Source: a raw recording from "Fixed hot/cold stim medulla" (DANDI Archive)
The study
The authors image live larval zebrafish by two-photon microscopy while the water flowing past them is warmed and cooled, to ask how neurons of the medulla represent hot and cold.

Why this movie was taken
It is one of many; optical planes were recorded one after another, each with its own run of the temperature sequence. This is plane index 2 of fish 73 (6 days old, nac -/-; Elavl3-H2B:GCaMP6s), aimed at the medulla; neighbouring regions may be included. The indicator sits in neuronal nuclei: each small spot is a nucleus, brighter when its neuron is active. One grey panel, 0.893 µm per pixel, 171 frames, 0-1068 s; each frame averages 15 raw frames (6.3 s), so faster events are blurred. Approximate temperatures: 24.8 °C at start; cooling 35-83 s to 20.4; warming in steps 83-231 s to 31.9; near 31.3 until 312 s; cooling to 20.7 by 417 s, drifting to 19.0 by 503 s; warming to 24.2 by 553 s; warming 632-673 s to 30.5; cooling 734-820 s to 25.9; cooling 876-923 s to 20.4; warming 975-1030 s to 27.0; then small changes. Fixed contrast, gamma 0.75, light smoothing; no motion or bleaching correction, so focus may drift. The picture may be rotated or mirrored.

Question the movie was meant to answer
Does the brightness of nuclei in this plane change with water temperature, and if so, which nuclei, when and where?

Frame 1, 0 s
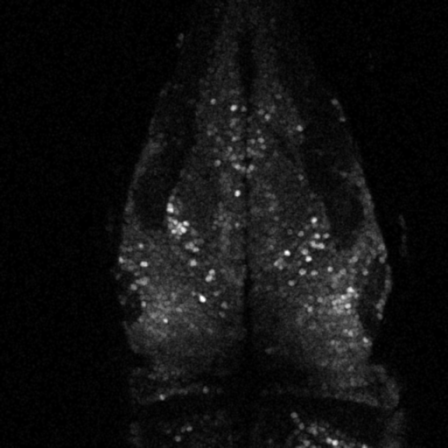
This is the hindbrain of a living six-day-old zebrafish, in which Elavl3-H2B:GCaMP6s places a calcium sensor in neuronal nuclei. When a neuron fires, calcium enters the cell and reaches the nucleus, so the signal reports activity slowly and leaves axon- and dendrite-rich neuropil dark. The two halves of the medulla meet at the dark midline and taper toward what is probably the spinal cord. The broad end is therefore probably rostral, with cerebellum and then midbrain beyond it.

From other work in larval zebrafish, trigeminal and other somatosensory neurons detect water temperature, and hindbrain circuits turn this into heat-on, heat-off and rate-sensitive signals that adjust swimming and turning. Warming and cooling the flow will test which medullary neurons follow temperature level, its rate of change, or neither.

At about 24.8 °C, before the first cooling, most neurons are dim while a minority are bright. These include a tight cluster at the lateral edge of one half, a looser scatter in the other half, and small groups beside the midline caudally. The bright cells may be tonically active, perhaps partly in response to the present temperature, but strong sensor expression or high resting calcium would look the same. Only changes over time can separate these.

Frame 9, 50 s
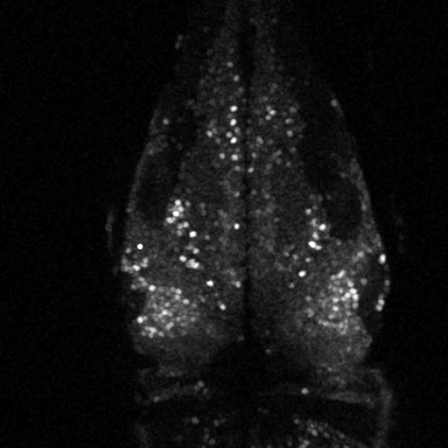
Neurons in the rostrolateral hindbrain become more active on both sides as the water starts to cool. In one half, a densely packed group is dim and diffuse until 31 s, then individual nuclei stand out by 44 s; by 50 s the group is about 1.4 times as bright as at 25 s. Its partner also strengthens, but part of its rise came by 25-31 s, so spontaneous activity may contribute. The simplest reading is shared cold-driven input, probably relayed from somatosensory neurons. Dense packing this far rostral could mean cerebellar granule cells, but that is a guess. Swimming or arousal triggered by the cooling would also recruit both sides, and one cooling cannot separate these.

A chain of peripheral cells beside one group brightens even more steeply, nearly doubling between 25 and 50 s. Cells outside the brain there could be cranial sensory neurons supplying the cold signal, although their identity is not shown.

The more caudal lateral clusters and the midline row stay bright before and during cooling and have changed little so far.

Many nuclei swapped between 0 and 6 s, probably a focus shift, so 6-31 s is the safer baseline than the first frame.

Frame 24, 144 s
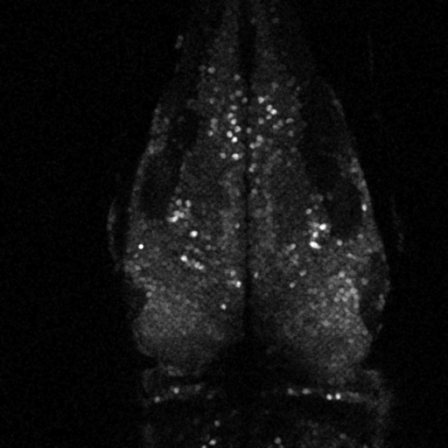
The rostrolateral neurons of both hindbrain halves behave like a cooling-driven population: they brighten until 75-82 s, as cooling ends, then lose half of that rise within about 7 s of warming and have mostly faded by 101 s. At 101 s the water was probably still colder than at 50 s, yet these cells were dimmer, which favours a response to falling temperature, or one that adapts, over a simple report of cold. Cooling-triggered swimming or arousal remains possible. The peripheral chain follows the same course.

Midbrain neurons join later, rising mainly from 57 to 82 s and fading after the rostrolateral cells, as expected if cold signals spread beyond the hindbrain. Many lateral medullary cells also strengthen by 82 s and weaken during warming. Caudal paramedian neurons rise modestly and largely persist, arguing against general dimming.

Two neurons at mirror-image positions on the lateral margins do the opposite: they light up at 88 s, peak at 94-101 s and fade by 126 s, so they may signal the start of warming out of cold.

The midbrain-border row brightens from 101 s, but one half had brightened as much at 25 s, before any change, so a temperature link is weak.

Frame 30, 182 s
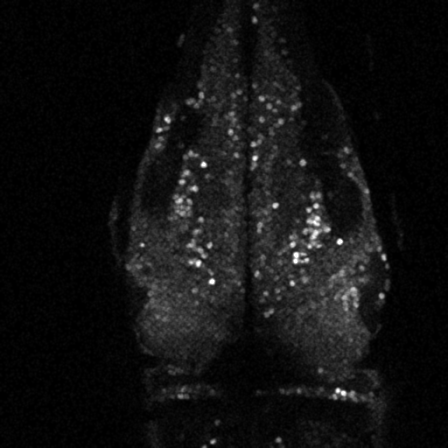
Lateral medullary neurons on both sides fire a brief synchronous burst at 157 s, about 15 s into warming, and another at 182 s, when the water is already held near 28.8 °C. Each burst appears within one 6 s frame in the lateral clusters, the bands toward the midline and a chain along one lateral edge. About a third or less of the added signal remains one frame later. Such timing fits calcium entering during a struggle or swim bout better than a graded report of temperature, and the second burst did not follow a warming step. Heat may still make such bouts more likely.

Many caudal paramedian nuclei dim at 157 s, so the tissue probably moved briefly, as a bout would cause; movement could therefore exaggerate the bursts by revealing other cells. Behaviour was not recorded here.

Between bursts, one lateral cluster stays brighter than it was at 24 °C, while its partner falls back to that level. Sustained warmth-linked drive is thus suggested only on one side.

The rostrolateral populations stay diffuse, supporting their link to cooling. The midbrain-border row brightens by 182 s in one half only, so it does not show a shared warming response.

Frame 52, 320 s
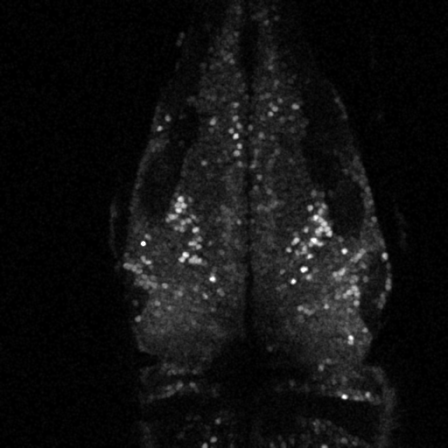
Neurons of one lateral medullary cluster and its medial band stay active while the water is held hot, running about 1.6 times their level at 24 °C between bursts. This fits sustained heat-linked drive there. The partner cluster rises less and, by 276-320 s, is no brighter than it was during the first cooling, so it does not simply report heat.

Bursts interrupt this sustained activity. Lateral clusters, bands and edge chains on both sides brighten within single frames at 214, 226, 251 and 308 s, then decay over the next one to three frames. The dip at 207 s is the gap between two bursts. Repeated struggling or swimming in heat would explain such shared, short-lived events, and the brief loss of some caudal nuclei at 251 s fits movement of the tissue. Motion could itself reveal some of these cells.

The rostrolateral groups stay close to their lowest level on both sides throughout the plateau. Only a few nuclei at the caudal border of one group are distinct at 276-320 s, so the groups as a whole remain cooling-linked.

The midbrain-border row flickers, strongest in one half at 188 s and again near 283 and 308 s, with no steady relation to heat level.

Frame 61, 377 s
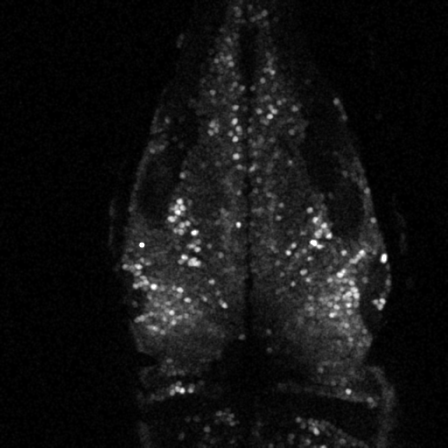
The rostrolateral hindbrain neurons respond to a second cooling on both sides, strengthening the case that they are cooling-driven. Their activity builds as a slow ramp: one half begins to rise at about 333-339 s and the other by 352 s, and individual nuclei then resolve from 358-364 s and are bright by 377 s. If the water fell steadily, the ramp began near 29 °C in one half and 27 °C in the other. Falling temperature can therefore engage them while the water is still warm, and the drive grows as it cools. Slow build-up of input, or cooling-triggered swimming, could also shape the ramp.

The peripheral chain rises more than twofold between 333 and 377 s, as in the first cooling. Midbrain neurons begin to rise as well, while the caudal paramedian cells have changed little.

The heat-linked lateral cluster and its medial band decline steadily over the same period, as expected when warmth is withdrawn. The opposite cluster stays bright, so its cells are probably tonically active or driven by more than heat. One nucleus beside the midline brightens from about 350 s, an early sign that cooling recruits other medullary neurons.

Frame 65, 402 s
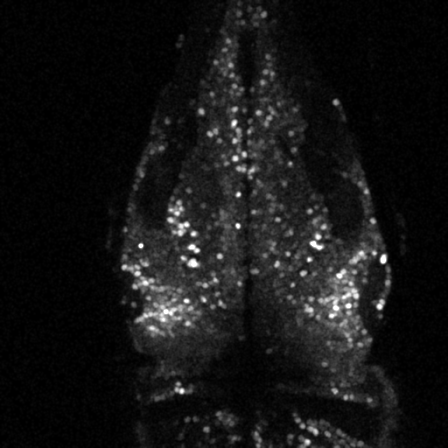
Cooling recruits the rostrolateral hindbrain neurons further on both sides. Their nuclei are already bright at 377 s, flicker at 383-390 s, then become brighter and more numerous by 396-402 s. If the water fell steadily, it had by then reached about 22-23 °C, within the range covered by the first cooling. This strengthens the link to cooling, although absolute cold could now contribute, and cooling-triggered swimming remains possible.

Midbrain neurons now show the largest proportional gain in the plane: their mean signal rises from about 1.6 to 2.8 times its lowest level between 377 and 402 s, as rows of nuclei light up together. They also rose late in the first cooling, so cold input probably reaches the midbrain after, or only more strongly than, it reaches the rostrolateral hindbrain.

More medial and caudal medullary neurons join in. The nucleus beside the midline continues its rise, and paramedian caudal neurons strengthen from 390 s. These gradual changes resemble recruitment of further circuits, perhaps downstream or swim-related ones.

The lateral medullary clusters diverge: one loses several outer cells by 390 s and keeps a bright core, as expected if heat-linked input is withdrawn, while the other stays mostly active. These persistent cells do not simply report heat.

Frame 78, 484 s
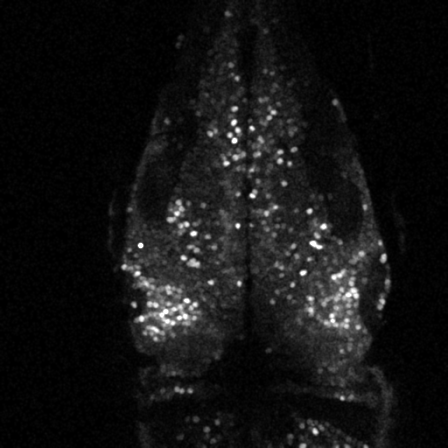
Rostrolateral hindbrain neurons remain active on both sides after fast cooling ends, so cold itself probably helps drive them. They peak at 427-440 s, as the water reaches about 20.5 °C. At 484 s, when it is cooling only about one-fifth as fast, they still keep roughly 70-85% of their rise. One side keeps a dense active group, while the other loses part of its outer chain after 440 s, perhaps through partial adaptation. This weakens the earlier preference for a falling-temperature signal: a mixed response to cold level and cooling, shut off by warming, fits better. Slow drift or continued swimming could also sustain it.

Midbrain neurons behave differently. They peak at 421-433 s at more than three times their lowest level, then lose about two-thirds of that rise by 484 s although the water keeps getting slightly colder. They therefore report mainly the cooling phase, or adapt strongly. The peripheral chain loses more than half of its rise as well.

Medial and caudal medullary neurons are widely active at 415-427 s, and many medial ones fade gradually by 484 s. The caudal paramedian group mostly persists, although the identity of its bright cells changes slowly, so gradual focus drift may contribute.

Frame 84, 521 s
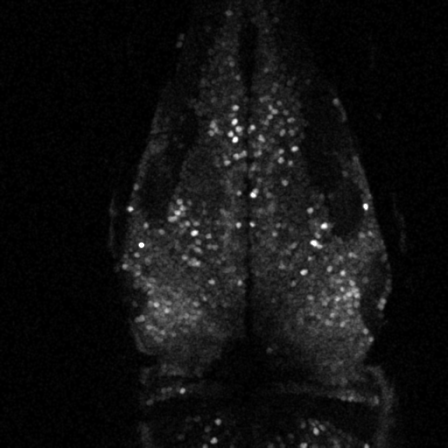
Rostrolateral hindbrain neurons switch off on both sides as the water begins to warm. Their nuclei stay bright through the cold drift to 503 s, start fading at 509 s, lose half of their rise by about 513 s and are mostly dim by 521 s, with one side keeping a somewhat more distinct core. If warming was steady, the water was only near 21 °C by then, about as cold as when these cells strengthened at 415-427 s. Cold alone therefore does not keep them active. Warming probably withdraws a cold-sensitive drive or recruits inhibition, supporting the mixed cold-and-cooling reading, although an end to cold-evoked swimming could look the same.

The mirror-image pair at the lateral margins lights up again, as at 88-101 s, and is strongest in both halves by 521 s. Both cells began rising at about 484 s, some 20 s before warming was recorded, so warming is not their only possible trigger; the long cold may also drive them.

Caudal paramedian neurons and many lateral medullary neurons persist as distinct nuclei, arguing against general dimming or focus loss. The lateral clusters do not strengthen, as expected if their heat-linked cells need warmer water. Some medial neurons fade by 496-503 s, before warming.

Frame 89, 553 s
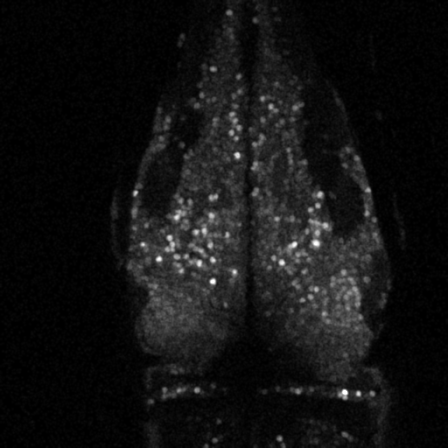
Warming is followed by activity in lateral medullary neurons on both sides while the rostrolateral neurons stay off. The lateral clusters and medial bands gain some active nuclei from 540 s, but most of the change comes abruptly at 553 s, when over a hundred nuclei across the hindbrain brighten within one frame. A burst this synchronous suggests a swim or struggle bout, like those at 157 and 251 s. Heat was not needed for it, because the water was only at 24 °C. One medial nucleus instead brightens steadily from 534 s, as expected of a slower recruitment by rising temperature.

The last rostrolateral nuclei merge into diffuse background by 540 s in one half, while the other keeps a weak core, extending the shut-off. The mirror-image pair at the lateral margins fades between 540 and 553 s, so its response ends although warming continues.

The midbrain-border row, almost silent in the cold, brightens progressively on both sides from 528 s, as it did at 101 s, reviving the case for a response to leaving cold. Caudal paramedian nuclei change between 534 and 540 s and some dim at 553 s, so tissue movement probably adds to the abrupt step.

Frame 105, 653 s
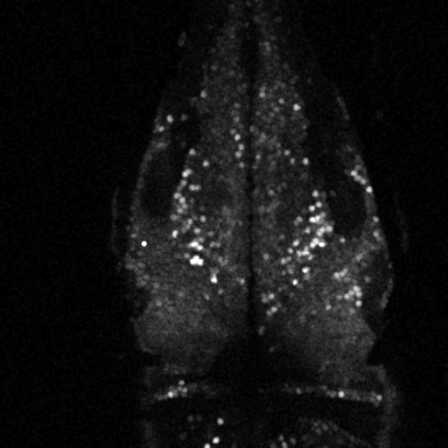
Lateral medullary neurons quieten while the water is held near 24-25 °C, then burst twice. During the hold, the medial bands thin out by 572 s, one lateral cluster falls back by about 597 s, and compact cores remain through 622 s. Some cells are thus probably tonically active, while the one-sided activity that lasted to 578 s fits a transient after-effect of warming or of the 553 s burst.

The first burst comes at 628 s, just before recorded warming begins at 632 s: lateral clusters, edge chains and some rostrolateral cells on both sides light up within one frame and fade by 641-647 s. The second comes at 653 s, near 28 °C, with clusters extending caudally and a lateral-edge chain. The first may be spontaneous, so temperature is not required for such bursts; a swim or struggle bout could produce both. Dimmer caudal paramedian nuclei at both times point to brief tissue movement. The rostrolateral groups are back at their low level by 653 s.

The midbrain-border row strengthens clearly on both sides from 628-635 s and stays bright to 647 s. It can therefore be active as warming begins from mild water, not only on leaving cold, although the burst coincides.

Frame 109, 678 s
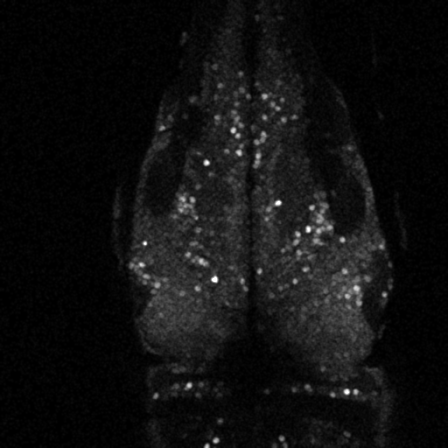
Lateral medullary neurons fall back from the 653 s burst even though the water is still heating to about 30.5 °C, so their summed activity does not simply track temperature. The clusters and medial bands dim at 660 s, burst again at 666 s in many of the same cells, and are clearly sparser by 678 s, just after warming ends, with compact lateral cores left. Onset within one frame and decay over one or two are what nuclear calcium would show after brief firing, so repeated swim or struggle bouts fit better than a warming response that adapts. Brief tissue movement probably contributes, because caudal paramedian nuclei become more distinct between the bursts. Bout-like bursts now recur every 10-20 s.

Two medial neurons, one in each half, brighten abruptly at 672 s and stay bright at 678 s, when the lateral cells have quietened. They are therefore not simply part of the burst. One had also flashed at 628 and 653 s, while the other was dim before, so late heat recruitment is possible but unproven.

The midbrain-border row has dimmed from its 635-647 s level in one half and flickers in the other. One bright medial neuron near the caudal end of the rostrolateral region persists, arguing against complete loss of the plane.

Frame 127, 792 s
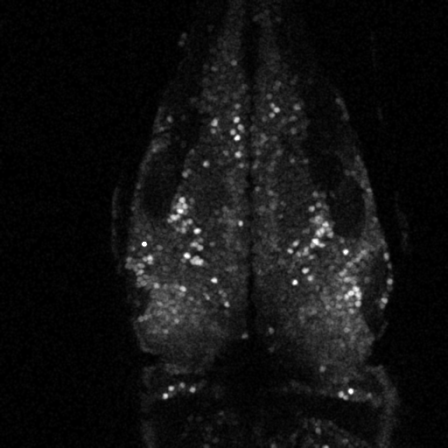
Rostrolateral hindbrain neurons respond to cooling again, on both sides, although the water is still warm. They stay mostly diffuse through the hot hold, begin to brighten between 754 and 773 s, and more nuclei stand out by 792 s. Cooling was slow until 765 s, so the water was about 30 °C when the rise began and 28 °C at 792 s. Falling temperature must contribute, perhaps relative to a baseline adapted to heat, though the response is still small and cooling-triggered swimming remains possible.

During the hot hold, lateral medullary neurons on both sides fire repeated short bursts, at 685, 704, 722 and 741 s, resembling those in the earlier heat and again suggesting struggling or swimming. Between them, one lateral cluster stays well above its level in mild water, then declines from 754 s as cooling takes hold. A medial neuron in the same half, bright since 672 s, also fades by 773 s. Both fit sustained heat-linked drive on that side. The opposite cluster stays bright into cooling, as it did in the earlier cooling.

The midbrain-border row brightens during this cooling from heat, reaching a high level in both halves by 779-792 s, so it is not specific to warming.

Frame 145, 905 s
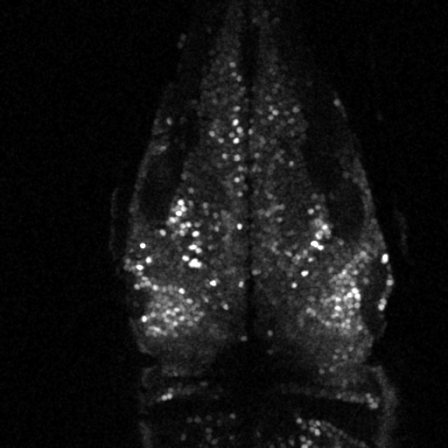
Rostrolateral hindbrain neurons respond to both the change in temperature and its level. They rise to a modest peak at about 817-823 s, partly fade as cooling pauses near 25-26 °C, and switch on strongly when it resumes. By 861-867 s one half has lost about 40% of its rise and the other most of it. Both begin to recover at 873-886 s and form dense, bright groups by 905 s. The renewed cooling is only slightly faster than before, so the much larger response probably reflects the colder water. The peripheral chain and midbrain neurons strengthen too, as in the earlier coolings. Cooling-evoked swimming remains possible.

A burst at 848 s interrupts the pause. Lateral clusters, bands and edge chains on both sides light up within one frame, with little loss elsewhere, so firing and not only a focus shift is likely. It comes in mild, nearly steady water, showing that such bursts need neither heat nor strong warming. One lateral cluster keeps brightening to 861 s and stays bright into cooling, so it does not code heat.

Many small medial nuclei also join by 905 s on both sides, perhaps downstream neurons. Caudal and lateral-edge nuclei change again at 867 s as the burst subsides.

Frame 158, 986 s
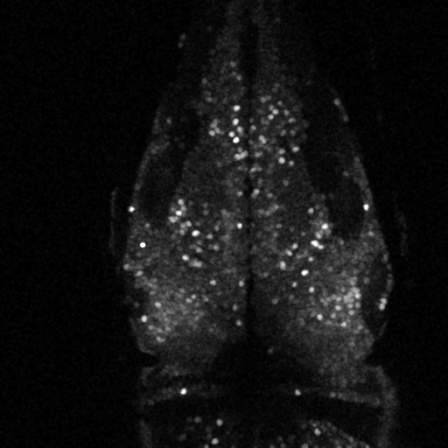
Rostrolateral hindbrain neurons stay active in steady cold, then switch off on both sides when warming returns. Their nuclei strengthen as cooling ends and are brightest around 930-942 s. They keep about 70-80% of that rise to 974 s while the water drifts to about 19.2 °C, with some decline, especially in one half's outer chain. They lose half of what remains within about 10 s of warming, and by 986 s, probably only near 21 °C, most have faded into diffuse background. Sustained cold drive plus a cooling component, withdrawn or inhibited by warming, fits both cycles. Swimming remains possible.

Midbrain neurons peak at 930 s and lose about half of their rise by 974 s while the cold continues, again following the cooling phase more than the cold. Caudal paramedian neurons instead rise steeply at 917-924 s, hold that level to 974 s and are still distinct at 986 s, arguing against general dimming and fitting a slower cold-level signal.

The mirror-image pair at the lateral margins switches on in both halves at 980-986 s. This is its third appearance on leaving cold, at the same two positions, which favours a real response over a focus shift.

Both lateral medullary clusters weaken at 986 s, so warming has not yet recruited them.

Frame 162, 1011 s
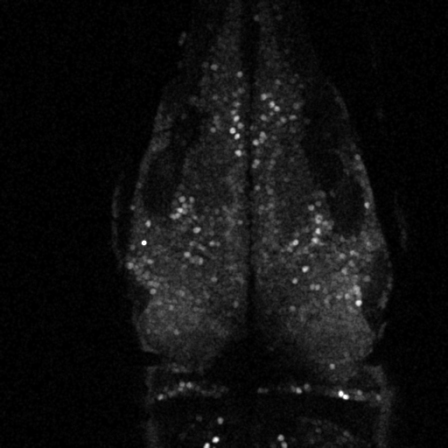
Neurons along the probable midbrain border become active as the water warms out of the cold, strongly in one half and weakly in the other. The row has only a few bright nuclei at 986 s, gains its first lateral cell in the stronger half at 993 s, and fills in progressively to 1011 s, near 26 °C. Similar rises came at 101 and 534-553 s, also from about 19-20 °C. The row was nearly silent in the coldest water each time, so release from cold-driven inhibition is possible. However, it was also active at 628-647 s and during cooling from heat at 779-792 s, so leaving cold is not its only trigger, and a focus shift tied to temperature could also repeat.

The mirror-image pair at the lateral margins peaks at 993 s and then fades, one cell almost completely by 1011 s, although warming continues. It therefore marks the start of leaving cold rather than warmth or warming in general.

Rostrolateral neurons complete their shut-off: one half is diffuse by 993-999 s, while the other's dense core thins out, leaving a few lateral-edge cells.

Lateral medullary neurons keep compact cores, with no burst like that at 553 s. Warming from cold to about 26 °C is thus not enough to recruit them.

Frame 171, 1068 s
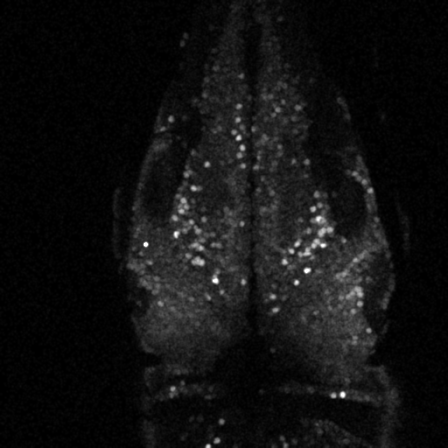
Lateral medullary neurons become widely active again on both sides in two short bursts, at 1018 s near the end of strong warming and at 1062-1068 s as the water rewarms from about 25.8 to 27 °C. Each starts within one or two frames and involves the bands toward the midline and caudal edge chains, as earlier bursts did. Swim or struggle bouts, perhaps encouraged by warming, are the likeliest cause, although caudal paramedian nuclei are lost or replaced at both times, so tissue movement contributes. Between bursts, at 1030-1055 s, mainly compact cores remain, with one cluster stronger than its partner, which fits tonic or warmth-linked drive there.

Midbrain-border neurons strengthen to 1030-1043 s, mainly in one half, and decline by 1055-1068 s, a response that outlasts the departure from cold.

Rostrolateral neurons remain low in both halves. A slight rise to 1055 s, clearest in one half, accompanies the small cooling from 27 to 25.8 °C and is gone at 1068 s once the water rewarms. It has the right sign for a cooling response but is too small to rely on. The strong bilateral response to the larger coolings remains the best-supported temperature effect.

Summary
Water temperature probably reaches this larval hindbrain through somatosensory neurons, whose input medullary circuits turn into activity that nuclear GCaMP6s reports slowly. Rostrolateral neurons on both sides were recruited in all four coolings (38-82, 333-440, 754-823 and 873-942 s), up to about twofold or more in mean signal. The response was small while cooling ended near 26 °C and large near 20 °C, fell when cooling paused (829-867 s), and kept roughly 70-80% of its rise through sustained cold. It lost half of its height within about 6-11 s of each warming. This fits drive from both cold level and falling temperature, withdrawn or inhibited by warming. Midbrain neurons and a peripheral chain rose in the same coolings but decayed more in steady cold; caudal paramedian neurons held their level.

Lateral medullary neurons showed two behaviours. Short synchronous bursts on both sides (for example 157, 251, 308, 653, 685 and 741 s) were commonest in hot water but also came at 628 and 848 s; swimming or struggling is likely. Between bursts, one cluster stayed more active in heat, while its partner was as active in cold. A mirror-image pair of marginal neurons lit up at each departure from cold.

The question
Yes, for cooling. Rostrolateral nuclei in both halves brighten with cooling and dim with warming, in all four cycles. The midbrain and part of the paramedian medulla follow cold too. Of 561 bright spots, 167 tracked cold in both halves of the recording and 24 tracked heat; the heat number is not clearly above chance. Two other larvae from the same study showed the same bilateral rostrolateral cooling response, so it is not peculiar to this fish or plane. Dim tissue changed far less than the responding nuclei, so sensor brightness alone cannot explain it. Heat-linked activity in one lateral cluster is suggestive. The pattern of visible caudal cells also drifted with temperature, so some apparent tuning may be focus. Swimming was not recorded, so arousal or movement could drive some responses.

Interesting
1. Rostrolateral neurons shut off early in warming, when the water was about as cold as during their earlier activity. This could mean inhibition by warming-sensitive neurons, or rapid withdrawal of excitation. I am fairly sure of the shut-off, not of its mechanism. Small warming steps from several cold baselines, with inhibitory neurons silenced, would test it.

2. Two neurons at mirror-image positions on the lateral margins brightened several-fold at 88-113, 484-534 and 980-1005 s, around each return from about 19-20 °C, and not with warming from 25 or 29 °C. They could be a dedicated signal of leaving cold. The second rise began about 20 s before recorded warming, so a late effect of cold is also possible. Repeated rewarming from graded cold levels, imaged in volume, would test it.

3. Lateral bursts occurred in about a quarter of frames above 29 °C and in very few below 24 °C, apart from cold recruitment itself. They could be heat-provoked motor bouts, or tissue movement exposing other cells. Tail tracking, or fictive recording in paralysed fish, would separate these.

